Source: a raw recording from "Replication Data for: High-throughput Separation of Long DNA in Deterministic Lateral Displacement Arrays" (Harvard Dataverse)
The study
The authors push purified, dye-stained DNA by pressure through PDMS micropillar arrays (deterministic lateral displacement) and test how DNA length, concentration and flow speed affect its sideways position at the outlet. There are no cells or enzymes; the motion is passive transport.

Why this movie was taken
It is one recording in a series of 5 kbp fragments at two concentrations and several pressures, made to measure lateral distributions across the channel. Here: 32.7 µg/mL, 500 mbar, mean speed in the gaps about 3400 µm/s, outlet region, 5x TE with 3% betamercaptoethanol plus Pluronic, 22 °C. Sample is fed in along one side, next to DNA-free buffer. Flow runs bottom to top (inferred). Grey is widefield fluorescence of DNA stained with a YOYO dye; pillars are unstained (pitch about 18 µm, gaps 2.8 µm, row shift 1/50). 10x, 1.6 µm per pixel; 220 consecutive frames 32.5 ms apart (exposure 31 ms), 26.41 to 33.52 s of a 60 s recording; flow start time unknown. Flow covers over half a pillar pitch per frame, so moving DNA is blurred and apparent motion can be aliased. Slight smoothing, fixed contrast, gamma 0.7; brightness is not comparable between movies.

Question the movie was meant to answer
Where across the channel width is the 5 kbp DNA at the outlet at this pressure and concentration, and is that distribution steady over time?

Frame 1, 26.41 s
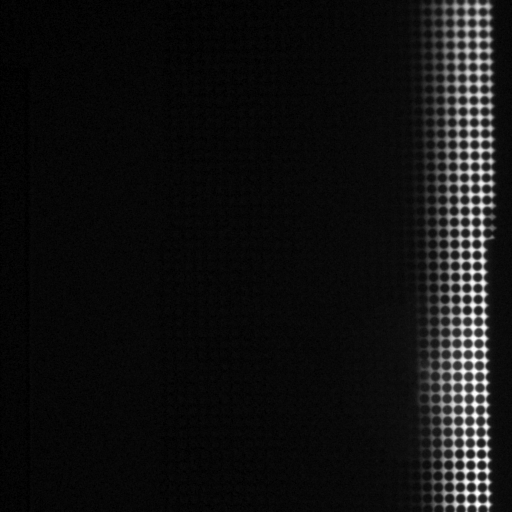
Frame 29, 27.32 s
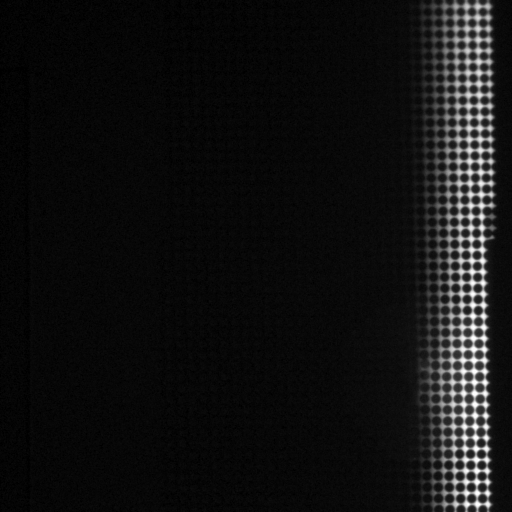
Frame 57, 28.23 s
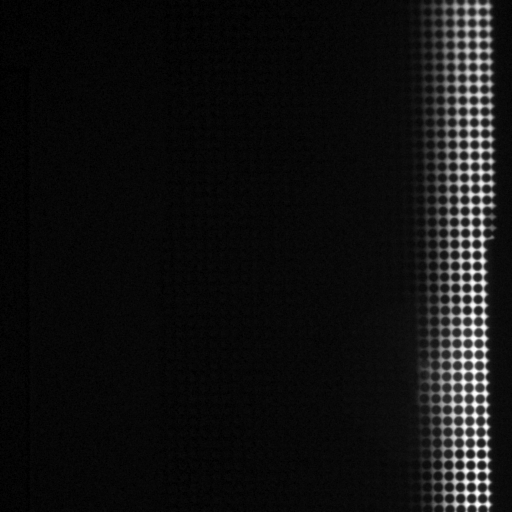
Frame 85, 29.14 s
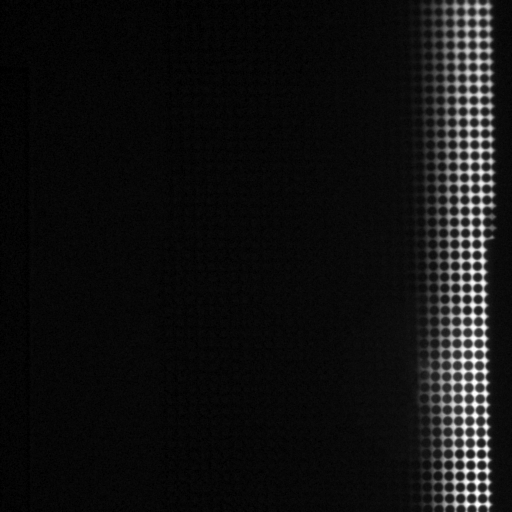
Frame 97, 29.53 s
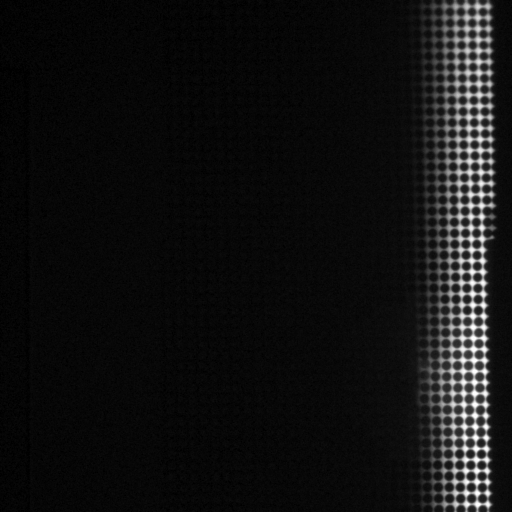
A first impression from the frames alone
New wall pores are DNA-poor although their only obvious fluid source is the DNA-rich neighbouring column. Seen: in every sampled frame the first pores of the added column are dim (about 30% of the neighbouring column by the notes' measurement) and fill along the inferred flow to about 80%. Slow sideways exchange alone, as the notes propose, does not explain a steady deficit. A pore fed only by DNA-rich fluid should eventually reach that concentration however slow the exchange, unless DNA-free fluid also enters or DNA is lost. Inference: the thin fluid layer that slips round each pillar into the new column may itself be depleted of coils, because a coil's centre cannot approach the pillar closer than its radius and sheared DNA can migrate away from walls, much like plasma skimming at a branch. The layer that changes columns is estimated at about 0.3 µm, close to coil size, so strong depletion is plausible. The notes report the same pores less dim at 10 and 20 mbar, where diffusion has more time to refill them, and at 2000 mbar with tenfold more DNA, which argues against a purely shallow or blurred corner. The mechanism is a guess.

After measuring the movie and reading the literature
Nearly blind wall pockets stay DNA-poor at 500 mbar
Where the side wall of a DNA-sorting array steps outward, the first three wall pores look, in all five movies, like side pockets with no visible passage along the wall; only in the 500 mbar movie do they hold about a third of the DNA of ordinary wall pores, and why is not settled.

The cause of the strongest deficit is not established: no free dye, depth profile, flow simulation or second wall step was available, and one corner was seen in five movies.

Stained 5 kbp DNA flows along one side of a pillar array whose rows shift by 1/50. Where the wall steps outward, a new column begins. The first reader saw that its first pores are dim and proposed that the fluid entering them had been skimmed of DNA.

The dimness is real. At 500 mbar the first three pores peak at 0.37, 0.32 and 0.31 of the neighbouring column, unsaturated and without drift. The described gradual filling is absent: pores 1-3 form a plateau and the fourth jumps to 0.75, then 0.81-0.88.

The jump sits where the wall gap opens. In 5 of 5 movies, 15 of 15 throats at the first three pillars pass only 0.03-0.07 of the adjoining pore light, no more than a blur model gives for a shut throat; the fourth passes 0.10-0.14. Pores 1-3 are thus blind or nearly blind pockets with side mouths. A leak far below 0.2 µm could remain.

Blind pockets exchange slowly. Diffusion on this outline gives 117-242 s. In the 100 mbar, tenfold more concentrated movie both pockets rise by 0.0010 per second. That is 1 of 5 movies: at 10 mbar one of two rises, while its neighbour dims; at 20, 500 and 2000 mbar none rises.

At 500 mbar pores 2 and 3 hold 0.36 of ordinary wall pores, against 0.75-0.89 elsewhere, and stay flat within about 0.0005 per second where 0.0014-0.007 was expected. The reader was right that slow filling alone is insufficient. A shallow corner is insufficient too, since the same pores are fuller in four movies. No plug is visible in the mouths, and bleaching is disfavoured by noise and along-stream light; neither is excluded. Skimming, about 17-20%, fits the weaker deficit at 10 and 20 mbar, but no leak is seen and the pockets are nearly full at 2000 mbar, where concentration, pressure and lamp differ together.

Could the recording produce it? Widefield light sums depth, so reduced depth mimics dilution, but not differently by movie. Frame averaging hides nothing found in fifths of the movie. The 7 s excerpt limits slopes and hides earlier history; exposure blur cannot empty a static pocket.

The paper averages over this corner and does not discuss it in the parts read. The nearest opened paper, PMC10893274, reports dynamic DNA-poor zones inside arrays; new here is only a static wall-step case. Free dye and a pressure series at one concentration and lamp setting would decide.

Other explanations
1) Reader's skimming: coil-poor wall fluid leaks through and flushes the pockets. For: steady deficit at 500 mbar, weaker at 10 and 20 mbar, pores 4-5 slightly depleted. Against: no visible leak path; a simple flush-versus-diffusion balance (my inference) predicts stronger depletion at 2000 mbar, where pockets are nearly full. Concentration, pressure and lamp change together there. About 20%.

2) Mouths partly plugged, or pocket history, in that recording: about 30%. For: no measurable exchange. Against: across the 500 mbar mouth the signal, relative to an ordinary row, falls smoothly from 1.0 to 0.35 with at most a slight dip (0.34 against 0.37) at pore 2, so no plug is seen; deeper mouth dips occur at 10 and 100 mbar. A transparent plug is not excluded. Run order and rinses unknown.

3) Photobleaching in stagnant pockets: about 15%. For: lamp dose per run not given; high-C files are labelled sola2/sola5. Against: noise implies a display-scale factor of about 2.4 between 10 and 500 mbar, and total stream light then agrees within about 15%, suggesting similar lamp if camera gain was equal; light at 10 mbar relative to 500 mbar does not fall downstream (1.97 to 2.01).

4) Shallow or blurred corner only: excluded as the whole cause (the same pores reach 0.75-0.89 elsewhere); may account for the last 10-20%.

5) Still filling from buffer at the calculated rate: disfavoured at 500 mbar.

6) Saturation, drift, repeated frames: excluded for the main-movie pockets.

About a third of the probability stays with causes not identified.

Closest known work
Nearest opened: PMC10893274 (keyword passages): DNA-poor dark regions and stagnation zones between pillars in DNA flowing through arrays. Same: local DNA-poor zones in a pillar array. Differs: dynamic, elastic, inside the array, high concentration. Left as new: static pockets at a wall step in dilute 5 kbp DNA, at one site.

PMC9250523 (opened, passages): colloids leave dead-end pores slowly, with vortices inside. Same: slow exchange with blind pores. Differs: 0.5 µm beads, emptying, no steady deficit reported in the passages read.

PMC11506467 (opened, passages): boundary correction in such arrays. Same: edges disturb the flow. Differs: cells, no blind pockets described.

PMC5038815 (abstract only): plasma skimming at a bifurcation. Same: proposed mechanism. Differs: blood.

PMC9686125 (abstract only): colloid delivery into dead-end grooves is slow by diffusion.

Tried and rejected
Saturation, repeated frames, drift: not the cause. Gradual filling: replaced by a plateau and a jump. Fluctuation correlation as an exchange clock: near zero, uninformative. Bleaching by noise and along-stream light: disfavoured, not excluded. Diffusion model: right order for 100 mbar high-C, fails at 500 mbar. Normalised throats, blur model and mouth profiles in all five movies and block-error slopes were added on re-checking; white-noise errors in a check were too small. The blur model puts regular throats at 0.60-0.70, more than the measured about 0.5, so it is only a guide. Measurements against my reading: flat 500 mbar pockets, no rise at 20 mbar, rise in only 1 of 2 pockets at 10 mbar where the neighbour was also dimming, unexplained mouth dips at 10 and 100 mbar. No flow or finite-size particle simulation was run. Literature searches found no match.

